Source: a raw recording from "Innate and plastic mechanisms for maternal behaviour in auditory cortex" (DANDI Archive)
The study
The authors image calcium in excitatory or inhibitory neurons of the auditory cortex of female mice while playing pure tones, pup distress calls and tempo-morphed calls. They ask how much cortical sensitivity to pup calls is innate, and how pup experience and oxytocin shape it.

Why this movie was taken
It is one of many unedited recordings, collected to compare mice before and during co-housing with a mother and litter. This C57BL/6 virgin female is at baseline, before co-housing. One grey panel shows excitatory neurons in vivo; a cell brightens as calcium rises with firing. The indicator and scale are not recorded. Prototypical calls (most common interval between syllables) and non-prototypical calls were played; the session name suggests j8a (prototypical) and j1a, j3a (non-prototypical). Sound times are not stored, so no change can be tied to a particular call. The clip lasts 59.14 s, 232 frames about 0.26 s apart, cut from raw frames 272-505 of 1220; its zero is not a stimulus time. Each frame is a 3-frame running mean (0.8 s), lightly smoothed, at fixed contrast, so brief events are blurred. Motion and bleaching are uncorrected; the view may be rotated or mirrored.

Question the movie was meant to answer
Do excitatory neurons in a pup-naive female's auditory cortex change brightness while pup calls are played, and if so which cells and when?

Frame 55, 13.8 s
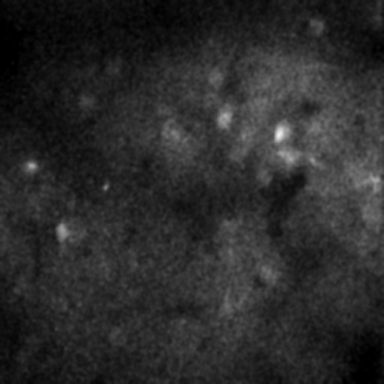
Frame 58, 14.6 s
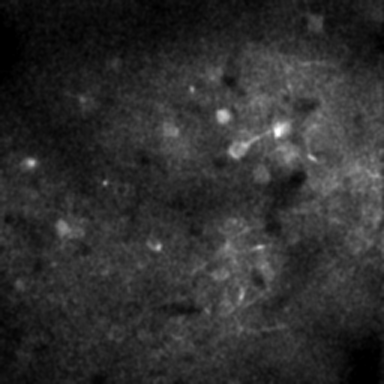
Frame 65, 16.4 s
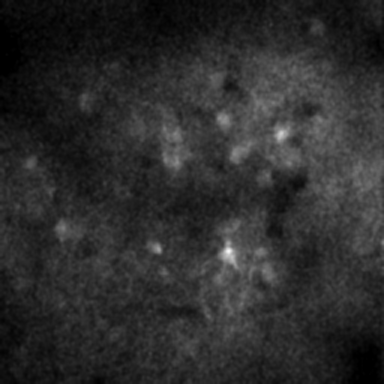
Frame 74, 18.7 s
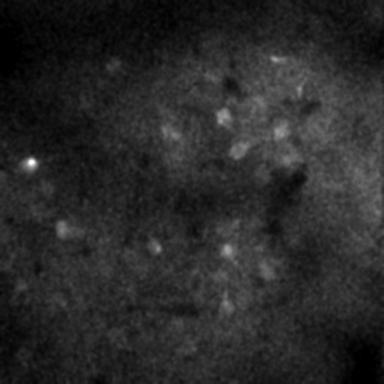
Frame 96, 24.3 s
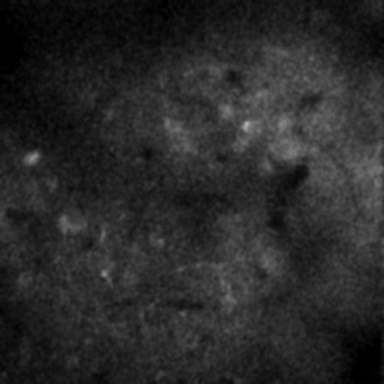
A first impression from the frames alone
Brain displacement follows the spot by about 1 s in three successive cycles and partly revisits the same plane. Seen: after the spot rises at about 13, 23 and 33.5 s, the field is shifted or blurred at 13.8, 24.3 and 34.6 s, then refocuses at 14.6, 25.3 and 35.3 s. The same short neurites beside the second bright neuron and below the vessel shadow are sharp at both 14.6 and 25.3 s. Inference: the mouse may make a stereotyped movement in each trial. Because the spot is already bright before the clear displacement, this displacement alone does not easily explain the spot. Established: sounds can evoke small body movements in mice. A trial-locked shift would also create false evoked responses in cells at the edge of the focal plane.

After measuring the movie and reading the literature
Brain jolts are frequent, not clearly sound-triggered
In this recording the brain image jolts about every three seconds, and three of those jolts follow a regularly repeating bright spot by one to two seconds, but they go in different directions and five other recordings show no such timing, so ordinary animal movement is the likelier cause.

A cortex imaged through a window moves when the animal moves, so the question is whether movement here is tied to the repeating calcium event the first reader called the spot. What cannot be tested comes first: there is no video, no sound times and no z-stack, and the clip holds 232 of 1220 frames.

The displacements are real in 3 of 3 named cycles. The field shifts by about 3, 5 and 4 pixels at 14, 24.3 and 35.1 s, sharpness falls, then recovers within about a second. Four patches agree in direction. The running mean blurs timing by about a quarter second but could not create such shifts. In these cycles the spot rises 1.3 to 2.0 s earlier, and over the clip its brightness does not follow displacement amplitude (r=-0.04). So displacement does not easily explain the spot. Two other spot events are less clean: at 2.3 and 54 s, displacement overlaps or precedes the rise.

A stereotyped movement in each trial is poorly supported. The three are among 16 excursions in 59 s, the largest of which lie outside the pattern. Cycle 2 moves opposite to cycles 1 and 3. The same neurites return at 14.6 and 25.3 s, but not in cycle 3.

Spot onsets fall at raw frame 2 to 4 modulo 40 in 6 of 6 events, and mean brightness is locked to that phase in 2 of 6 movies. A 40-frame sound trial is therefore likely but undocumented. Against this clock, displacement is not significantly locked here (p=0.15), although an added locked 3-pixel excursion would be detected in 90% of runs, nor in 0 of 5 other movies is locking found. Four of those five have the power to show 3 pixels. The fifth, the same mouse at baseline, does not; there, excursions at the matching phase occur in 2 of 6 cycles, as chance predicts.

The main contrary result is that 6 of 6 spot rises are followed by an excursion 1.0 to 2.06 s later (p=0.009). The window was chosen afterwards; correcting for that gives p between 0.011 and 0.21.

Displacement does matter for measurement: 2 of 6 regions dim by 10-13% at excursion peaks, in keeping with known z-motion artefacts. Spontaneous and sound-triggered twitches are both known in auditory cortex studies.

The best reading, at about 65%, is recurrent movement not timed to the cycle. A late sound-linked movement in this one recording is not excluded. Folding the full raw file at 40 frames would decide. The source paper could not be opened.

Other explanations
1. Sound-linked movement in this recording, variable in direction: about 22%. For: 6 of 6 lags; sounds evoke small movements in mice. Against: published onsets are <50 to 100 ms, here peaks come 1.0-2.05 s after spot onset; direction reverses; window-corrected tests mostly fail; 0 of 5 other movies. Long calls, habituation or call identity could still explain the difference and are untested.
2. Movement with its own rhythm near one third of 10.24 s, aligned by accident: about 6%. Median gap 3.3 s fits; gaps are irregular.
3. Displacement makes the spot (focus artefact): about 4%. Against: cycles 1 and 3 rise during steady dy and no correlation with amplitude. For: displacement overlaps or precedes the rise in 2 of 6 events. Out-of-plane shift alone is not excluded without a z-stack.
4. Registration, scanning or display artefact: about 3%. The 3-frame running mean blurs times by about 0.26 s either side and can soften moving frames; it cannot make a 3-5 px shift. The contrast is fixed. Excerpting 232 of 1220 frames is what limits the cycle count and can make chance alignment look regular.

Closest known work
Nearest: PMC13326863 (opened in passages): in mouse auditory cortex, whisking with whole-body twitches occurs spontaneously and also after tones, latency 67-100 ms. Same area, same spontaneous-or-triggered question; differs in tones, video, and no image shifts.
PMC9905016 (opened in passages): sounds evoke small movements, stereotyped across trials and mice, some <50 ms. Differs: filmed movement and electrophysiology in visual cortex.
PMC7318612 (opened in passages): z-shifts of several microns during behaviour give false two-photon signals, and breathing, locomotion or licking move the brain. Same artefact concern; visual cortex.
PMC8387235 (opened in passages): photometry and unit recordings, nothing seen on image movement.
Left as new: only a possible 1-2 s lag after a repeating event in one movie, not secure.

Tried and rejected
First tracking script failed on a library argument (redone). Phase-randomised surrogates near 10.3 s, main movie: sharpness p=0.0075, amplitude 0.36, speed 0.18, dy 0.25; with block shifts sharpness p=0.076. In rec_15981117 sharpness is locked (p<0.001) while displacement is not; probably brightness raising the sharpness score, untested. A 0.25-1.6 s lag window gave 4 of 6, p=0.26. Lag spread p=0.04, 0.06, 0.89 by threshold. Withdrawn: the earlier statement that rec_15981094 is a fair fold test (its injected excursions are missed), and the first false-response test using a median filter, which is insensitive. Repeated as change at 15 excursion peaks against one second either side: 6 of 6 regions dim on average; 2 of 6 beyond chance, uncorrected (-12.6 of 128, p=0.016; -12.4 of 96, p=0.019). So displacement can dim some cells by about 10-13%; the spot itself -6.6 of 95, p=0.12. Multiple tests were not corrected.

